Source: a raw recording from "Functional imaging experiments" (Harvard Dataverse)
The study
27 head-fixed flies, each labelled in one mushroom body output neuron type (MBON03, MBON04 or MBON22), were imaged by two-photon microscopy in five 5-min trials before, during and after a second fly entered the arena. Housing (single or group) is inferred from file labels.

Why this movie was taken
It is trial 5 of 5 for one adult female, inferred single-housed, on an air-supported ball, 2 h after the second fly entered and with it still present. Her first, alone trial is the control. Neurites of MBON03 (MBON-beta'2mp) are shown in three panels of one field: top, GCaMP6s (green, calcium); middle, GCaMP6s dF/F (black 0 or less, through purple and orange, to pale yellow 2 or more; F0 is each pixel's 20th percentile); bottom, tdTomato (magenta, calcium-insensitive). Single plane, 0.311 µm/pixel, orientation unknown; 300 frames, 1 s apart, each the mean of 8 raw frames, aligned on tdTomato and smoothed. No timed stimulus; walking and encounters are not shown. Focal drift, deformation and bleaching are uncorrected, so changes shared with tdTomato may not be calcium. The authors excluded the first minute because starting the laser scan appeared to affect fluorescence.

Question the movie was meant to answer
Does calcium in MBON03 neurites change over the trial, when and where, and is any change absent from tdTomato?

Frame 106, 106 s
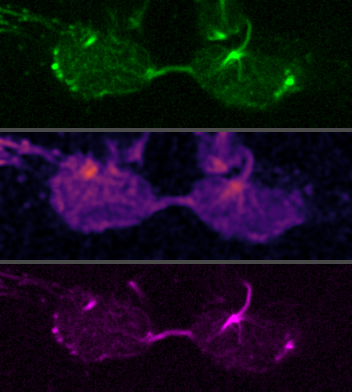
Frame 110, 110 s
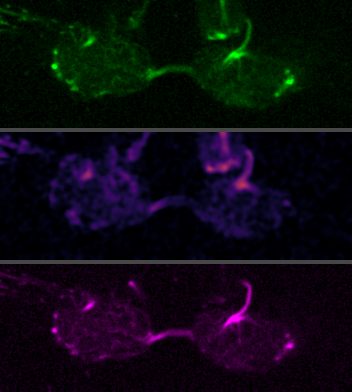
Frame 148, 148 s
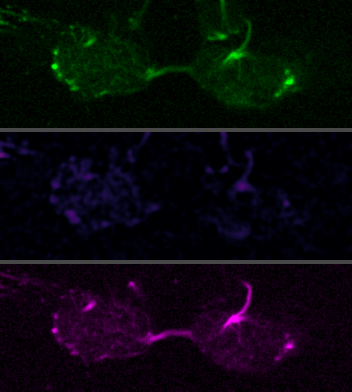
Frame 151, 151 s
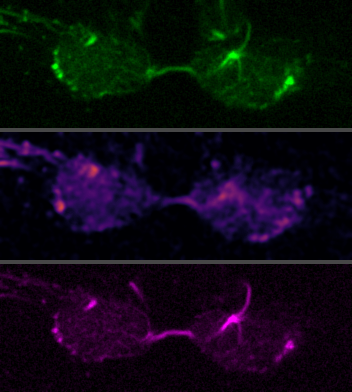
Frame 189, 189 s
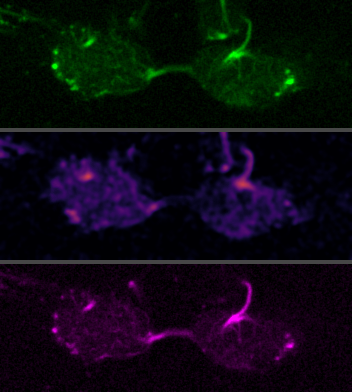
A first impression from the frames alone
A midline compartment holds calcium for seconds after the dendritic mesh has cleared, in several bouts. Seen: at 110-112 s the process and patch remain bright while the mesh on both sides has dropped. The same mismatch appears at 246-248 s, with the mesh at baseline. After the last bout the patch peaks near 297 s, several seconds after the mesh. Similar planes were compared for the 108-110 s, 246-247 s and 298-299 s points. Inference: if this is MBON03 output neurite, output calcium could outlast dendritic drive and extend the signal sent downstream. Slower extrusion, local axonal input or a different cell in the driver line are alternatives. tdTomato is very weak here, so local focus is not excluded.

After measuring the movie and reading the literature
Lingering glow is probably a different brain cell
In all five recordings of one fly, a patch that sometimes stays bright after the labelled neuron's dendrites have dimmed carries the green calcium sensor but almost none of the red marker, so it is probably another cell caught by the labelling rather than this neuron's own output holding calcium.

The first reader saw a process and patch above one arbor of MBON03 staying bright after the dendritic mesh had dimmed, and proposed that MBON03's output neurite holds calcium longer than its dendrites. What that needs, a repeatable lag at matched depth, came out against it: shared activity of patch and mesh peaks at zero lag in four of five trials and has no significant peak in the fifth.

Single mismatches are in the pixels. At frames 111-112 the patch is at 0.81 and 0.76 dF/F, the mesh at 0.38 and 0.32. The brain jumps in depth every few seconds, so each frame was compared with frames showing the same tdTomato picture and mesh calcium. The 111-112 excess is the largest in the trial. At 246-247 it is only at the 95th and 87th percentiles, and the last bout has no good match; deficits as large as the excesses also occur.

The stronger evidence concerns identity. In five of five trials of this one fly the patch has green signal but little red: red/green 0.13-0.19 against 0.84-0.95 in the mesh, and near zero once green bleed-through is removed. Bleed slopes are not perfectly uniform, and in three trials a small red remainder is possible. With mesh calcium and depth removed, patch and surrounding neuropil fluctuate together (r 0.84-0.92, five of five), also with a region on the mirror side. MBON03's neck joins weakly in three trials (0.03-0.07) but more here (0.42) and at 1 h (0.23), so the separation is not complete.

Seen: a tdTomato-poor structure with partly independent calcium. Untested: which cell it is and why it lacks tdTomato. A second cell is the best inference. One driver for MBON03, MB002B, shows MBON03 alone with reporters at one genomic site and adds MBON01 (MBON-gamma5beta'2a) at others (Aso 2014). MBON01 dendrites fill the gamma-lobe tip beside the midline (established anatomy), a plausible place for such a block. Driver and sites are not in the record, and the source paper was not found.

Could processing make this? Each frame averages eight raw frames, so a depth jump within one second blends planes; dF/F amplifies dim pixels; rigid alignment on tdTomato cannot follow a tdTomato-poor structure, and one plane cannot exclude it moving separately. These could create or shape individual tails. They would not readily create a five-fold red/green difference in five trials, which is in the averaged green and magenta panels, though fixed display contrast makes the ratios relative. The practical lesson is modest: in this fly, MBON03 masks should exclude this block.

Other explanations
1. MBON03 output compartment with slow clearance. For: the 110-112 s excess is the largest of the trial and a 2-3 s filter fits better here. Against: red/green about five times lower than the mesh in 5 of 5 trials, no fixed lag, bouts without the mesh. About 0.08.
2. Focus alone. For: patch red and green change by equal fractions (0.86/0.85, 0.70/0.77, 0.25/0.25); process R2 from depth alone is 0.64-0.69 here; the 246-247 and last-bout excesses are not exceptional or not matched. Against: equal fractions are also what bleed-through gives; the 111-112 excess survives matching. As sole cause about 0.07; as a contributor, likely. A depth shift that MBON03's tdTomato does not register is not excluded.
3. Driver-independent GCaMP leak, for example into Kenyon cells. Untested; would still be another cell and is counted in the 0.85. Autofluorescence is less likely because it fluctuates in bouts and its red/green slope equals that of GCaMP bleed.
4. MBON03 axon poorly filled by tdTomato. Untested; beaded axon-like neurites at upper left do carry it.

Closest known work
PMC4273437 (Aso 2014; passages opened), nearest. Same: MB002B labels only MBON-beta'2mp with reporters in attP18, but also MBON-gamma5beta'2a with reporters in VK00005, and additionally MBON-beta'2mp_bilateral in attP2, so one reporter can show a cell the other misses. Differs: no calcium; whether this fly carries MB002B is unknown.
PMC4416108 (Owald 2015; passages opened). Same: GCaMP6m in MBON-beta'2mp and MBON-gamma5beta'2a together; calcium transients in dendrites and presynaptic boutons. Differs: odour-driven, GCaMP only.
PMC6664352 (compartment calcium review; opening only): compartments can differ within one neuron.
Left as new: only that such a tdTomato-poor structure is present, and spontaneously active, in this fly's MBON03 recordings.

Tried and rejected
Fixed lag: best filter time for the patch was 1, 3, 4, 8 and 0 s across the five trials (before, this trial, alone, during, 1 h) and the correlation peak was at 0 s in four; rejected. Positive controls (neck, left blob, edge boutons) gave r 0.83-0.94 at lag 0.
My own first significance (3-4 SD at 246-247 s) used only eight matched frames; the whole-trial null does not support it, so it is withdrawn.
Patch red as a focus marker: dropped, as it is mostly bleed-through.
Red of 'during': displaced 104 px left and 2 px down, realigned at r 0.97; its depth regressors in checks came from the unaligned panel with matching masks.
Excluding the box from the depth regressors could have drawn its edges; keeping it changes nothing.

